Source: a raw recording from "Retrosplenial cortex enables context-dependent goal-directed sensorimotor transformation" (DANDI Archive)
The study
Thirsty head-fixed mice lick for water within 1 s of a 3 ms single-whisker deflection, rewarded in only one of two alternating background noises; licking after a 10 ms tone is always rewarded. The authors ask how context changes cortical activity flow from sensation to movement.

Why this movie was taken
One of many sessions imaging left dorsal cortex through cleared skull, with calcium-insensitive controls in other mice; not chosen for its content. Awake male, GCaMP6f in layer 2/3 excitatory neurons (line inferred); brighter means more population calcium, but blood volume and movement also alter brightness. One widefield panel, no single cells: dF/F minus each pixel's 25th percentile in the clip, -3.4% (black) to +5.2% (white), no haemodynamic or motion correction. Anterior right, lateral up, midline at bottom; top right corner is outside the brain. 200 frames, 0-29.85 s, 15 raw frames averaged per frame (0.15 s), lightly smoothed; 27.8 µm pixels. Pink noise (whisker rewarded). Whisker 2.9 s, first lick ~3.3 s; tone 12.2 s, lick ~12.9 s; tone 24.6 s, lick ~25.4 s; all watered. Other movements unlisted. Approximate atlas positions (x from left, y from top, %): whisker S1 36,42; S2 34,26; auditory 26,18; tongue/jaw S1 61,41, M1 74,52; anterolateral motor 80,66; whisker M1/M2 70,81; retrosplenial 43,90.

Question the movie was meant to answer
Does dorsal cortical brightness change around the stimuli and licks, where and when, and does it differ between whisker and tone trials?

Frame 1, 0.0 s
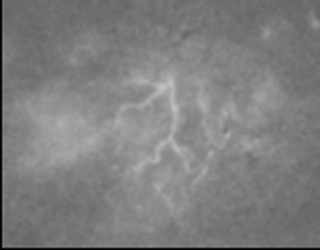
The system is the left dorsal cortex of an awake, thirsty mouse, where layer 2/3 excitatory neurons probably carry GCaMP6f, so brightness pools the calcium of many cells' dendrites, axons and somata. A whisker deflection normally reaches barrel cortex (S1) through brainstem and thalamus within tens of milliseconds, then engages S2 and whisker motor cortex; a tone reaches auditory cortex. Either signal must be converted into a lick, which involves anterolateral motor and tongue/jaw cortex. Pink noise makes the whisker rewarded here, so this clip compares two sensory routes to the same action. At 0.15 s per frame, fast steps between areas will largely merge.

The cortex is now between stimuli, 2.9 s before the whisker deflection. Most areas sit close to their low baseline, with no distinct focus in barrel or anterolateral motor cortex. A diffuse patch posterior to barrel cortex, probably visual and neighbouring association areas, is modestly raised, perhaps from ongoing activity or arousal. The sharp tree that branches toward the midline follows surface vessels, probably middle cerebral artery branches. Those vessels likely hold less light-absorbing blood than at their darker moments, for instance because they are narrower, so their brightness is not neuronal firing.

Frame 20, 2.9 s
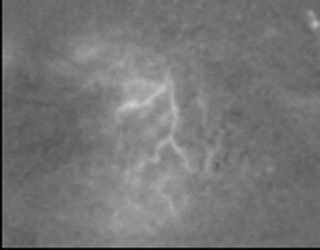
The cortex spends most of this interval in ongoing, spontaneous activity, then reaches the whisker deflection. The diffuse posterior signal, probably visual and association cortex, fades, strengthens again around 1.5 s, shifts further posterior and is gone by 2.9 s. Rises and falls within about half a second fit changing synchrony among local populations better than slow blood-volume change, though uncorrected haemodynamics or movement could contribute. Anterolateral cortex also quiets, while tissue near retrosplenial cortex is modestly raised from about 2.4 s, before the stimulus.

At 2.9 s barrel cortex brightens in a compact focus, with weaker signal laterally toward S2 and auditory cortex. This averaged frame probably includes the first tens of milliseconds after deflection, so the focus may be the start of thalamus-driven calcium entry. It overlaps an artery branch and is no larger than the earlier spontaneous swings, so the next frames must confirm it. The arterial tree otherwise persists, supporting its vascular origin.

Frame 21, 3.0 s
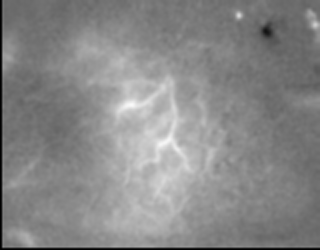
Sensory cortex is now more active over a wide area, about 0.1 s after the whisker deflection and before the first lick at about 3.3 s. Barrel cortex brightens further, joined by tissue toward S2 and, more broadly, by cortex medial to it, probably limb and trunk S1 and parietal association areas. This speed fits calcium entry as thalamic input recruits layer 2/3 and excitation spreads through cortico-cortical axons. The medial spread could also reflect body movement or arousal starting before the lick.

Whisker and anterolateral motor cortex rise only slightly, without a clear focus, so this frame does not show a sensory-to-motor relay. The arteries brighten too, and the strongest barrel signal still lies along one, so part of it need not be neuronal. New paired bright and dark spots anterolaterally, with fresh streaks posteriorly, suggest the tissue shifted slightly, so a purely whisker-evoked reading remains provisional.

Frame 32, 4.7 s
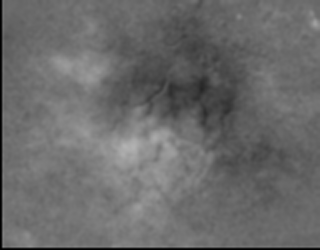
The cortex shifts from a brief whisker-related response to a strong medial burst, then probably to a vascular response. Limb and trunk S1 rises by about 3-4% and peaks in the frame starting at 3.15 s, just before the first lick, as the barrel focus begins to blur into the spread. Early body movement, its sensory feedback and motor-to-sensory input could drive this. The compact focus favours calcium entry, because calcium-insensitive control mice show none around licking. One control does brighten in frontal, midline and posterior tissue, so the modest anterolateral motor rise, and the posteromedial corner that stays at the display ceiling from 3.15 to 4.2 s, need not be neuronal.

Medial S1 fades by 4.2 s but briefly brightens again at 4.4-4.5 s, as the displacement spots vanish. A second movement or the tissue settling back could explain this. By 4.7 s tongue/jaw S1 and neighbouring lateral cortex darken, with a weaker extension toward anterolateral motor cortex, and much of the arterial tree loses bright contrast or turns dark. About 1.4 s after licking began, this fits functional hyperaemia: active tissue dilates its arterioles, and more blood absorbs the light.

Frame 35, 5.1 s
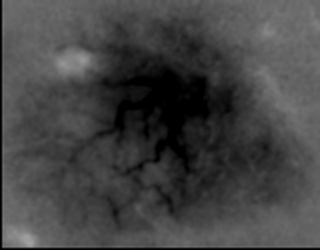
The cortex is now dominated by its blood supply. The arterial branches darken along most of their visible length by 4.8 s, most strongly in the lateral trunks around barrel and tongue/jaw S1, and deepen out to the finer medial and posterior branches by 5.1 s. Darkening without bright partner edges argues against tissue displacement, and calcium-insensitive control mice develop similar dark trees after rewarded licks, which strengthens the case for functional hyperaemia about 1.5 to 1.8 s after the first lick. Active neurons probably relax arteriolar smooth muscle. In other work, astrocyte calcium amplifies dilation to sustained rather than brief stimulation (PMC9780254), and dilation spreads upstream to pial arteries (PMC7481125); this tree does not resolve its direction.

Tissue between the branches dims too, probably from added microvascular blood plus fading calcium in limb and trunk S1, so neuronal suppression cannot be inferred. The apparent vessel widening partly reflects the display floor.

A patch near auditory cortex brightens by 4.8 s and persists, possibly reflecting local activity, as no tone has been played. The posteromedial corner, at the display ceiling during the movement, stays only faintly raised.

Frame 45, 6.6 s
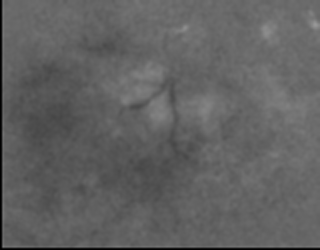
Blood volume in the cortex peaks and then falls back, ending most of the hyperaemic response about 3 s after the first lick. By 5.4-5.6 s darkness fills the tissue between the arteries, from tongue/jaw S1 into limb and trunk S1. This fits dilation reaching small arterioles and capillaries, centred on and near the cortex that brightened most around the lick, though the display floor hides the true depth and peak. The auditory patch has faded by 5.4 s and the posteromedial edge by 5.8 s.

Recovery is steep between 5.6 and 6.2 s, beginning laterally and lingering in medial S1. Arteriolar smooth muscle probably regains tone as dilator signals decay and blood drains, but such a quick rebound may also include new calcium. By 6.6 s only thin arterial trunks stay dark, while soft patches brighten beside them in tongue/jaw S1 and just anterior to barrel cortex. These could reflect renewed activity, perhaps with licking or whisking, or local blood loss. Posterior cortex, probably visual, dims slightly, from lower activity or later blood filling.

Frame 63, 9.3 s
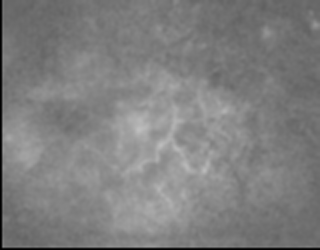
The cortex's arteries finish reversing their dilation, while its neurons probably return to shifting spontaneous activity. The last dark trunks disappear between 7.0 and 7.7 s, and fine medial branches over limb and trunk S1 turn bright by 8.0 to 8.4 s, remaining so at 9.3 s. Arteriolar muscle has probably narrowed them again, leaving less absorbing blood. This could be a return to the resting state seen before the whisker, an undershoot after hyperaemia, or slow vasomotion (rhythmic arteriolar tone, near 0.1 Hz in other work), which would make the earlier dilation less securely lick-driven.

Between the vessels, brightness moves too quickly for simple vascular recovery: tissue near retrosplenial cortex brightens within one frame at about 6.8 s and fades by 8.4 s, as visual cortex and a strip toward auditory cortex peak. By 8.9 s visual cortex has dimmed and barrel cortex is brighter; at 9.3 s the focus lies just anteromedial to it. No listed stimulus occurs here, so ongoing network activity, unlisted movement or arousal could produce this. The sequence alone does not establish a travelling wave.

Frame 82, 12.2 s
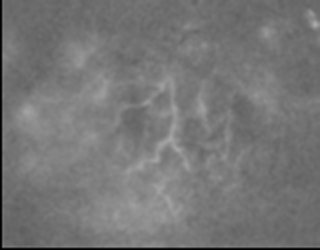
The cortex continues shifting spontaneous activity before the tone, now with a clearer reversal in medial barrel and neighbouring S1. The focus there at 9.3 s spreads by 9.6 s and gives way to dimming by 10.2 s, which persists through 12.2 s. Falling calcium is the simplest start. Later microvascular filling could deepen it, although the adjoining arterial branches stay bright and show no upstream dilation. Tissue nearer tongue/jaw motor cortex is brightest near 10.2 s, perhaps with unlisted licking, but changing bright-dark details there leave movement possible. Posterior, probably visual, cortex then gathers a compact focus that peaks near 11.0 s and fades by 12 s, so spontaneous activity moves between areas without any listed event.

The main arterial tree keeps its low-blood contrast, favouring a sustained resting-like state over a brief undershoot. Its anterior loop fades by 10.8 s, so segments may adjust tone locally.

At 12.2 s, as the tone arrives, auditory cortex has a compact focus, and tissue between S2 and barrel cortex another. Auditory cortex was already raised from about 11.6 s and the second focus from 11.7-11.9 s, so neither can yet be called tone-evoked.

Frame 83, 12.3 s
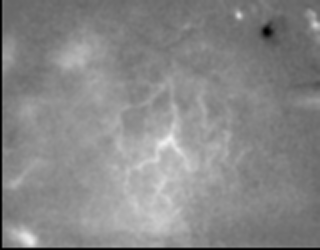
The cortex begins a tone-associated response, with auditory and medial sensory areas more active about 0.6 s before the first lick. The auditory focus brightens by about 1% and broadens within 0.15 s, fitting thalamic input that recruits local layer 2/3 neurons. Because it was already raised, only this increment could be tone-evoked. Barrel cortex rises by nearly as much but forms no focus of its own, unlike at the whisker deflection, and the focus toward S2 merges into the brighter background. The auditory response is therefore distinguished by its compactness, while the shared rise is less specific.

Limb and trunk S1 brightens more, with tissue toward retrosplenial cortex, resembling the medial spread after the whisker. Both stimuli may therefore trigger an early orienting movement or arousal, with body feedback adding input. The medial arterial fork also brightens, too fast to be mainly vessel narrowing. Bright and dark spots return anterolaterally, with new bright streaks posteriorly, so tissue shift probably contributes and supports movement before licking; a calcium-insensitive control also brightens along the midline as it moves. Anterolateral motor cortex shows only a faint, unfocused rise, giving no visible relay yet.

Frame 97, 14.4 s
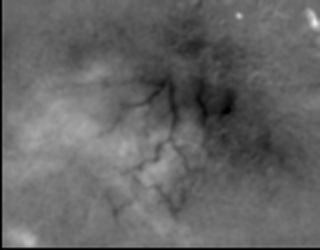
The cortex moves from strong prelick activation to a second vascular response. By 12.6 s, before the lick at about 12.9 s, the auditory focus has faded, while limb and trunk S1 brightens strongly, with a smaller focus near face S1. Body movement and its sensory feedback probably drive much of this, as in the whisker trial. Frontal cortex rises modestly, more diffusely than a motor command would predict and no more than a calcium-insensitive control does during licking.

Limb S1 partly dims by 13.1 s, then medial, barrel and posterior cortex brighten again at 13.4-13.8 s. A control mouse shows a similar late posterior rise, so this phase need not be calcium. Midline tissue stays high until 13.8 s with the dark displacement spot, suggesting a held posture.

Tongue/jaw S1 darkens by 14.1 s and lateral arteries darken out to medial branches by 14.4 s. The dark spot resolves by 14.1 s, but its bright neighbour stays, so tissue has not fully returned to its earlier position. The similar delay after licking supports functional hyperaemia with either stimulus, although the roughly 9.6 s since the last one still permits vasomotion. Patches in medial S1 and posterior to barrel cortex stay bright between dark arteries, suggesting continuing calcium activity or microvessels not yet filled.

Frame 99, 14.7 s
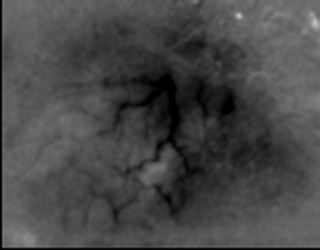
The arteries deepen their dilation, and the cortex's signal passes from mixed calcium and blood to mainly blood. Within 0.3 s the trunk between barrel and tongue/jaw S1 goes from thin to strongly dark, the medial fork follows, and finer posteromedial branches emerge. This stage comes about 1.8 s after the lick, matching the whisker trial. A whisker deflection is therefore not required, so movement, licking or reward is the likelier shared drive. Vasomotion remains possible.

The response is not uniform: a branch beside tongue/jaw S1, dark earlier, loses contrast as the main trunk darkens, perhaps because it regains tone sooner or the surrounding tissue changes.

Posterior, probably visual, cortex and the posteromedial edge dim together, consistent with falling calcium plus microvascular filling. Tissue within the medial fork dims least and stays sharply bordered by arteries, so it may be a territory that fills later, though residual activity could contribute. Faint anterolateral arcs suggest slight renewed tissue shift.

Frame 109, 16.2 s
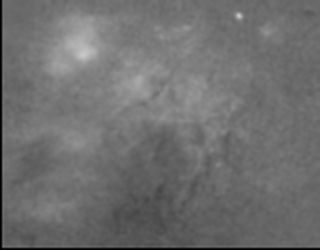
Blood volume peaks in the cortex, then falls steeply. By 15.0-15.2 s darkness fills the tissue between the arteries in tongue/jaw and medial S1, and the territory within the medial fork, spared at 14.7 s, dims as well. That supports later microvascular filling there, though fading calcium could add to it. The peak comes about 2.3 s after the lick, near the whisker trial's delay.

Between 15.5 and 15.9 s most tissue recovers, lateral cortex first, as arteriolar muscle probably regains tone. By 16.2 s the arteries have almost vanished, while medial S1 stays slightly dark, again resembling the whisker trial. A lick-linked response fits this repeat, but so does vasomotion at about 0.1 Hz; the next lick, about 12.5 s after this one, can help separate them.

Auditory cortex brightens from 15.8 s into a strong focus, joined by tissue near S2 and barrel cortex. With no listed tone, this probably reflects ongoing activity or sound and touch from movement. Fine paired lines beside tongue/jaw S1 suggest slight tissue shift.

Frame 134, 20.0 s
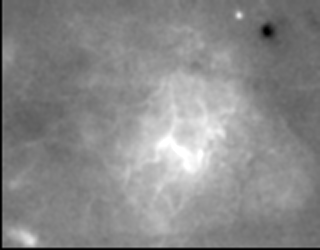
The cortex passes from shifting spontaneous activity to a strong burst in limb and trunk S1, with no listed stimulus or lick. The auditory focus fades by 16.8 s as cortex medial to it brightens; barrel and neighbouring S1 follow at 17.4 s, then broad posterior, probably visual, cortex at 17.7-18.3 s, which dims by 19.4 s. Arterial branches turn bright from 17.4 to 18.8 s, about 5 s after the lick as in the whisker trial. This fits their muscle regaining tone, though the roughly 10 s spacing still permits vasomotion.

By 20.0 s medial S1 brightens intensely around the arterial fork, with a smaller patch at the posteromedial corner and a modest, diffuse frontal rise. The dark anterolateral spot reappears, while the bright spot about 0.8 mm away has persisted since 12.3 s. The two are therefore not one displaced feature: the tissue held a small lasting offset and has now shifted again, so the mouse probably moved. This resembles both prelick responses, making movement and its sensory feedback likelier than whisker or tone input. The corner patch probably reflects that shift too. If arteries darken about 2 s from now, neither stimulus is needed for hyperaemia.

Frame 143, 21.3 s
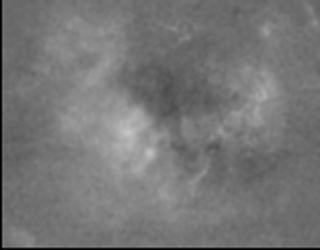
Limb and trunk S1 fires in two bursts with no listed stimulus or lick, the first exceeding the display ceiling at 20.1 s and subsiding by 20.4 s. The second peaks near 20.9 s and reaches further posteromedially. Dimming and rebrightening within half a second fit synchronous calcium entry better than blood volume, perhaps from two limb or postural movements. The paired displacement spots fade by 20.7 s as new anterolateral streaks appear, suggesting a changed position.

By 21.0 s activity extends into posterior parietal cortex and, more weakly, toward auditory cortex, as S1 next to barrel and tongue/jaw cortex dims. By 21.3 s only the posterior part and a patch lateral to tongue/jaw motor cortex remain raised. The arterial fork has lost its bright contrast, with short dark segments nearby, so dilation may be starting about 1.3 s after the first burst. That would come about 7 s after the last onset, earlier than regular 0.1 Hz vasomotion predicts, but the smooth dimming could also be falling calcium.

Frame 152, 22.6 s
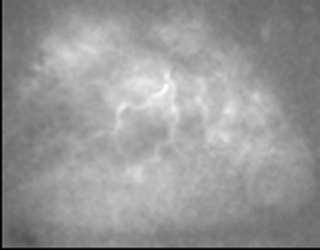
Medial cortex completes a brief, local vascular response, then cortical signal rises broadly. By 21.6 s the arterial fork in limb and trunk S1 turns dark, and by 21.8 s surrounding tissue dims too, about 1.7 s after the first burst. The earlier dark segments were therefore probably the start of dilation. It is strongest near the bursting S1 and weaker in lateral trunks than after licking, which favours local functional hyperaemia over regular vasomotion and shows that neither listed stimulus is required; falling calcium also contributes.

A patch just anterolateral to tongue/jaw motor cortex stays raised throughout, possibly with unlisted orofacial movement, while tongue/jaw motor cortex itself dips until about 22 s. Auditory cortex brightens from 21.9 s without a listed tone, and by 22.6 s the signal has risen across much of sensory and frontal cortex, by about 4% in tongue/jaw S1. Bright arteries return from lateral to medial between 22.2 and 22.6 s, consistent with regained tone. So fast and large a rise probably includes new calcium entry, perhaps from arousal or movement, although a calcium-insensitive mouse shows broad rises of about 2% over a similar time. Tissue within the fork lags, perhaps because its microvessels drain later.

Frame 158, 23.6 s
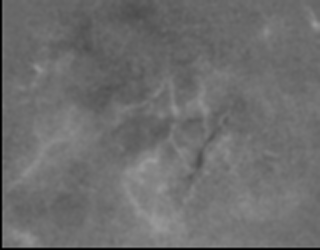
The cortex ends its broad brightening about 1 s before the next tone. Auditory and barrel cortex peak near 22.8 s, with a compact focus in medial S1. Lateral areas then fade first, posterior, probably visual, cortex stays high until about 23.1 s, and medial S1 toward the midline lasts beyond 23.4 s. A widespread rise and fall within about a second fits synchronous calcium, perhaps from arousal or movement. Smaller swings of this kind occur without a calcium sensor, so blood volume could also contribute, and the staggered fading need not be a travelling wave.

The main arterial branches lose their bright contrast by 23.3 s and partly regain it by 23.6 s, so their brightness at 22.6 s probably reflected more than regained muscle tone. A separate vessel medial to tongue/jaw S1, running toward the midline outside the arterial tree, darkens from 23.1 s and sharpens. Local filling after the sustained activity in nearby motor cortex could explain it, though an adjoining bright edge leaves tissue shift possible. Tissue within the fork remains dim, consistent with slow microvascular emptying.

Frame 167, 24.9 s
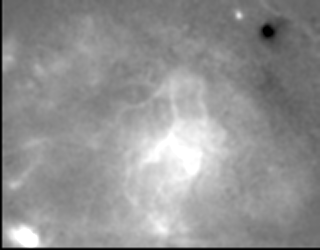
The cortex goes from a quiet interval through a small orofacial burst to strong tone-associated activation. Medial S1 and posterior areas fade by 24.0 s, as barrel and nearby sensory cortex dim. Tongue/jaw S1 then forms a compact focus at 24.3 s that weakens by 24.6 s, before the tone could account for it. Local neurons were probably driven by an unlisted mouth or jaw movement. The dark vessel just medial to it loses contrast by 24.3 s and turns bright by 24.6 s, consistent with a brief dilation reversing, though tissue shift remains possible.

Auditory cortex was already rising from 24.4 s, but it gains a further 1.1% and a compact focus at 24.75 s, matching the increment at the first tone, then fades by 25 s. By 24.9 s, about 0.5 s before the lick, limb and trunk S1 exceeds the display ceiling while frontal cortex rises only diffusely. This repeats the earlier prelick pattern. An intense anterolateral dark spot shows strong tissue shift, so body movement and its feedback probably contribute. The sharply bordered posteromedial corner switches on with that spot in each trial, so displacement or midline vessels explain it better than calcium.

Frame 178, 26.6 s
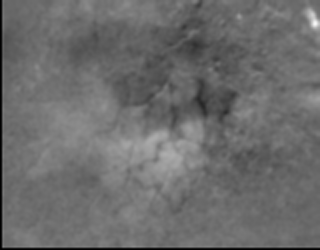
Cortical activity moves within sensory cortex as the mouse licks, then gives way to a third vascular response. By 25.5 s, just after the lick at about 25.4 s, the limb and trunk S1 burst has shifted posteromedially, while a second focus strengthens at the lateral edge of S1, close to tongue/jaw cortex. That second focus began by 25.2 s, so preparatory mouth movement or motor input may contribute before tongue feedback. Auditory cortex falls below its surroundings by 25.7 s and stays dim, from ended activity or local blood filling. Frontal cortex rises modestly and broadly, fading by 25.9 s; it still gives no distinct relay.

Medial and posterior cortex brighten again at 26.1-26.4 s, as after the earlier licks; a calcium-insensitive mouse has a similar late posterior rise, so this need not be neuronal. The arteries lose bright contrast by 25.9-26.3 s and turn dark by 26.6 s, about 1.2 s after the lick. This onset tracks the lick and preceding burst, further favouring activity-linked hyperaemia over regular vasomotion. Dark territories end sharply at arteries, suggesting unevenly timed microvascular filling. Posteromedial S1 stays bright between dark branches, so residual calcium or later filling is likely. The dark displacement spot vanishes by 26.6 s as anterior streaks appear, indicating another tissue shift.

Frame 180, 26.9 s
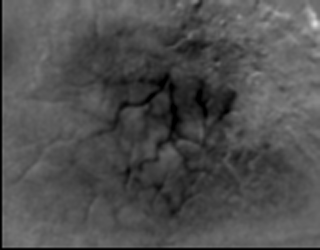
The arteries rapidly deepen their dilation, about 1.3 to 1.5 s after the lick, and blood overtakes calcium as the main signal. The trunk between barrel and tongue/jaw S1 turns dark by 26.7 s, then strengthens with its medial and posterior branches by 26.9 s. At 26.6 s fine medial branches were already dark while part of this trunk was still bright. That order hints at dilation conducted upstream, but the bright surrounding tissue exaggerated branch contrast.

Limb and trunk S1 loses most of its brightness, from falling calcium and probably microvascular filling; tissue within the fork again dims least, supporting later filling there. Anterolateral motor cortex also darkens, perhaps hyperaemia after its modest activation. Fresh anterior streaks and bright vessel edges show renewed tissue shift, which may sharpen some contrast but cannot explain the connected dark tree. Onset about 12.5 s after the previous lick-linked one, with another dilation between, further weakens regular vasomotion.

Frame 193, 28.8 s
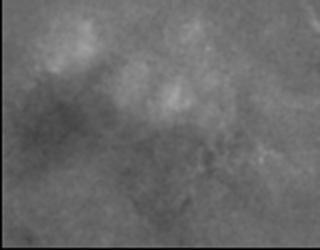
Cortical blood volume peaks near 27.0 s, about 1.6 s after the lick and sooner than the roughly 2.2 s of the earlier trials, with a weaker fall in tissue brightness. The arteries hold near-maximal dark contrast until about 27.6 s and lose most of it by 28.5-28.8 s. Their muscle probably regains tone as dilator signals fade. Lateral sensory tissue recovers first, while medial S1 stays slightly dark at 28.8 s, as after both earlier rewarded licks.

Tissue between the arteries does not follow one smooth vascular recovery. It brightens sharply by 27.4 s, barrel cortex forms an artery-bordered patch by 27.9 s, and broad sensory cortex dims again by 28.2 s. These reversals suggest calcium fluctuations over falling blood volume, though anterior streaks show tissue shift until about 27.9 s.

By 28.8 s auditory cortex, tissue between barrel cortex and S2, and a focus just posterior to tongue/jaw S1 are raised, while posterior, probably visual, cortex dims. Similar lateral patches followed the earlier licks at about this delay, so part of what I called ongoing activity at 16.2 s may be linked to licking, reward or vascular rebound.

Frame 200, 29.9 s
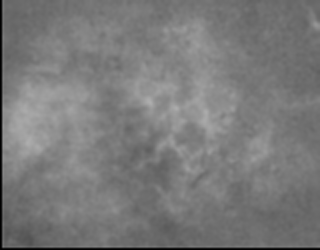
The cortex ends the clip returning to its resting pattern, with narrowing arteries and ongoing activity moving posteriorly. The auditory focus lasts until 29.1 s and fades by 29.6 s. Posterior, probably visual, cortex recovers from its dimming and rises by about 1% from 29.7 to 29.9 s, fast enough to suggest calcium entry. This area was also bright about 5 s after both earlier licks, but it peaked at several other times too and had been raised from 16.4 s in the first tone trial, so a fixed link to reward or licking is not supported.

Fine arterial branches over medial S1 turn bright from 29.4 s, about 4 s after the lick, again fitting regained tone. Tissue between them stays dim, consistent with slower microvascular emptying. Lateral S1 and a patch near tongue/jaw motor cortex remain raised, perhaps with mouth movement.

Across the clip, whisker and tone trials differ mainly in brief barrel versus auditory foci; the medial S1 burst and later hyperaemia are shared. One whisker trial and tissue shift keep that comparison provisional.

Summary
Layer 2/3 neurons in left dorsal cortex receive sensory, motor and arousal signals; their calcium brightens the tissue, while arteriolar dilation, probably triggered by their activity, darkens it. Before the whisker stimulus, posterior, probably visual, cortex fluctuated spontaneously. Barrel cortex formed a focus at 2.9-3.0 s; auditory cortex, already raised or rising, gained about 1.1% at 12.3 and 24.75 s. Before each first lick, limb and trunk S1 then brightened by 3-4% (3.15, 12.45 and 24.9-25.0 s), probably with body movement and its feedback. Calcium-insensitive controls lack this focus, but one shows frontal, midline and posterior-vessel brightening, so the modest frontal rise need not be neuronal.

Blood then dominated. Arteries darkened 1.2-1.5 s after licking, followed by the tissue between them (strongest near 5.4, 15.1 and 27.0 s), and arteries lost most dark contrast by about 3 s after the lick. A smaller dilation followed unlisted S1 bursts at 20.1-20.9 s. Between events, brightness shifted among auditory, barrel, posterior and medial areas, and by 29.9 s the arteries looked narrow again.

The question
Partly. Brightness changes around every stimulus and lick. Barrel cortex formed the leading focus in the whisker trial (2.9-3.0 s), whereas both tones gave a compact auditory increment and no barrel focus (12.3, 24.75 s), although auditory cortex was already active before each. Limb and trunk S1 then brightened before the lick in all trials, and similar hyperaemia followed (4.8-5.6, 14.4-15.2, 26.6-27.6 s), so late phases look shared. Frontal areas showed no distinct sensory-to-motor relay. One whisker trial, 0.15 s averaging, tissue shift, spontaneous events and uncorrected blood signals prevent a firm comparison, and the clip cannot test context.

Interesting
1. Arteries darkened at 21.6-21.8 s after S1 bursts without a listed lick or reward; the second burst (20.9 s) came once the displacement spots had faded, favouring calcium. Movement-related activity may suffice to dilate them. Moderately sure, although unlisted licking is possible. Test: combine body and jaw video with reflectance imaging, and compare unrewarded movements in calcium-insensitive mice.

2. Tissue within the medial arterial fork stayed bright while arteries darkened (14.7, 26.9 s), then stayed dim as arteries rebrightened (22.6, 29.9 s). Its microvessels may fill and drain late; residual or falling calcium could mimic this. Low to moderate confidence. Test: two-photon imaging of capillary diameter and red-cell flow with a separate calcium signal.

3. Medial and posterior cortex brightened a second time 0.5-1.2 s after each lick, around the onset of arterial darkening (4.2-4.5, 13.4-13.8, 26.1-26.4 s). A calcium-insensitive mouse shows a similar late posterior rise, so settling tissue or a brief fall in blood volume may explain it. Moderate confidence that it is not purely calcium. Test: align many haemodynamically corrected trials to licks and compare them with calcium-insensitive mice.

